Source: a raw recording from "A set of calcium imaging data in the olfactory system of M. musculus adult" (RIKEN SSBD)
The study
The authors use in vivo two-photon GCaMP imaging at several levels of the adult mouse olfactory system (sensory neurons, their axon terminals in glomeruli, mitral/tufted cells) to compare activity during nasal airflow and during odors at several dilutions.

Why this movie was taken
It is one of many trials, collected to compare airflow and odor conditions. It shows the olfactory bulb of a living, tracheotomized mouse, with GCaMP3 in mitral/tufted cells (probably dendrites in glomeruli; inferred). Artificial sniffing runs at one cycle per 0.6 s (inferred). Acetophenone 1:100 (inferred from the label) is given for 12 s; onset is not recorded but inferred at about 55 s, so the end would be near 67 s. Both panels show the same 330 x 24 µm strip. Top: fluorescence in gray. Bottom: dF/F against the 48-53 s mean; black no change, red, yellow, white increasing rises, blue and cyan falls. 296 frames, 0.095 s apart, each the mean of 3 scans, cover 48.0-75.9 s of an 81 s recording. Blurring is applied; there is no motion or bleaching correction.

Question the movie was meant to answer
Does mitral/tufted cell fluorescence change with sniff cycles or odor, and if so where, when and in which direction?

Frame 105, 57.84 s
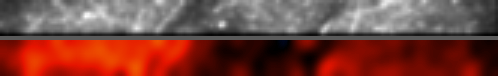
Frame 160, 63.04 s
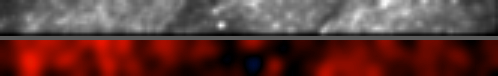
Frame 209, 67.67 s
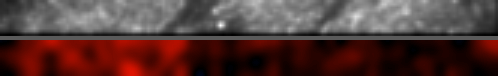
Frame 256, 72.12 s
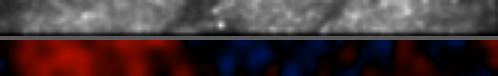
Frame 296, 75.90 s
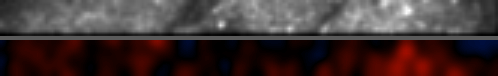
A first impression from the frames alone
Neighbouring glomeruli end the same odor exposure in three different ways. The frames show a shared pulse at 67.10 s. The brightest patch is then near baseline at 67.67-67.86 s and the middle patch turns negative, while the strongest responder is strongly raised again at 67.86 s and stays raised through 72.12 s. One shared gas offset should not produce three outcomes unless the receptors differ in affinity or the circuits differ. Odorant retained in mucus acting on a high-affinity receptor is a plausible cause, but the middle patch's fall needs a second process such as inhibition or adapted airflow drive. The earlier notes already describe this divergence. Cause is inference, and odor timing is itself inferred.

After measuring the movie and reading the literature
Neighbouring smell units end one odor differently
In all four recordings of one spot in one mouse's smell-processing region, after the odor stopped one patch stayed active for seconds, its neighbour dipped below its resting level, and a third returned to about rest within half a second; why is not known.

The tests that would show the cause cannot be run on these files: no sensory-terminal imaging of this field, no other dose, no blank trial, no valve record. What can be shown is the pattern and its repetition.

In one strip of mouse olfactory bulb, three presumed glomeruli share an odor, an air stream and an indicator. When the odor appears to end, the right patch falls to about its resting level within half a second. Over the next three seconds the middle patch lies 6-10% below its own rest, and the left patch 7-21% above. This order holds in 4 of 4 trials of this field, each judged against that trial's pre-odor range. These are repeats of one odor in one field, not four independent cases.

The boundaries of the claim matter. In the main movie, half of the right patch dips as low as the middle one. The middle patch was already declining during the odor, and in movie 24 its drop at offset is no larger than steps at other times. In movie 21 the left patch is back under 5% after 1.7 s. After 72.6 s the right patch rises again, so a late raised level is not peculiar to the left. Image shift is too small to matter, bleaching does not fit the middle patch's recovery, and subtracting local background keeps both the left rise and the middle dip in 4 of 4. Sniff averaging removes the phase differences that exaggerate single frames. Three-scan averaging and blurring are the same before and after and would blunt differences between patches.

Why? For the middle and right patches, weaker effective drive by sniffed air is the leading reading. A sine fit finds less sniff modulation after odor in 4 of 4 trials for both, but a peak-to-trough measure does so in only 3 of 4, and in the middle patch the loss starts during the odor in 3 of 4. Adaptation and inhibition remain unseparated. For the left patch, lingering odorant predicts odor-like, sniff-locked responses; only movie 22 meets both parts, and movie 24 meets neither. Persistent circuit activity is as likely. A rebound at offset is not established.

The first reader's observation is confirmed, with the right patch narrowed to its mean. The point that one offset needs more than one process is reasonable; retained odorant is untested. Differences between glomeruli in how they end a response are in print, most closely in PMC8059884, which I opened. Left as new is a repeated example after a long odor, with a dip below an air-driven baseline beside a lasting neighbour. The source paper was not found and may show these traces.

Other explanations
- Retained odorant at a high-affinity receptor (first reader): about 0.4 for L. Only 1 of 4 movies (22) meets both the phase and modulation predictions. It does not explain M's dip.
- Irregular bursts or persistent activity in L: L has other slow bumps (m21 near 71 and 74 s, m25 near 73 s); does not alone predict a raised mean in 4 of 4; about 0.45.
- Offset rebound in L: step above the range of other times in 24 (+6.9 against a maximum of 6.4) and 25 (+9.5 against 5.2), inside it in 21 and 22, and the four-trial mean rises about 1 s before offset; about 0.15.
- Lateral inhibition of M by L: M's dip is deepest in 21, where L is lowest; weak evidence against (n = 4); about 0.15.
- A slow decline of M begun during the odor, merely uncovered at offset: supported by M near or below zero before offset in 21 and 24 and by its early loss of sniff modulation; part of the adaptation reading, and the best account of 24.
- Scattered or out-of-focus light: the gap falls 6.5-10.9 points and the spot 2.5-9.6 at offset, so it adds to M's step; gap subtraction does not remove M's dip. The subtraction weight is my choice.
- In-plane motion, bleaching: too small, and M recovers. Small focus change: not measurable in one plane; below 0.1.

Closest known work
- PMC8059884 (opened; passages, not figure images): nearest. Glutamate imaging on mitral/tufted dendrites: for the same odor glomeruli differ; the commonest pattern returns rapidly to baseline, others have 'prolonged increases that returned slowly to baseline after odorant offset', and some are suppressed. Its abstract finds little evidence for direct mitral/tufted suppression by inhibition. Same: glomerulus-specific endings. Left as new here: a 12 s odor, and repeated trials of three neighbours with one dipping below an air-driven baseline after offset.
- PMC4219419 (opened): 15 s odor; tufted cells fast on/off, mitral cells slow rise and decay and occasional off responses. Differs: cells, not neighbouring glomeruli.
- PMC3578271 (opened): off and inhibited responses in juxtaglomerular neurons.
- PMC3610170 (opened): apparent offset responses from sniff bursts in awake mice; here sniffing is described as artificial (inferred) and is regular.
- PMC11908152 (opened): excited and suppressed mitral/tufted glomeruli, acetophenone included; no offset analysis in the passages read.
- PMC5951802 (opened in part): habituation during 30 s odor.
- PMC8127944 (opened): analysis leaves out onset and offset.
- PMC4585128 (not opened; openings): weaker responses after 30 s odor, reflecting reduced peripheral input.
- Patterson 2013 and Matsumoto 2009 (not opened; titles in the reference list): odor afterimage, persistent mitral discharge.

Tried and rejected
- Offset-locked rebound in L: 2 of 4 movies beyond the null range, and the mean rises before offset. Not claimed.
- Retained odorant by phase and modulation of L: 2 of 4 by each, both in 1 of 4. Neither accepted nor excluded.
- Loss of sniff modulation as a firm, offset-specific result: 4 of 4 by sine fit, 3 of 4 by peak-to-trough, and in M present late in the odor in 3 of 4. Narrowed.
- M distinct from every part of R: fails in the main movie. Narrowed to whole R.
- M following a later offset in 24 as timing proof: its step there is within the null range. Withdrawn.
- In-plane drift and scattered light as whole causes: not supported.
- All ten searches were used; an eleventh was refused.

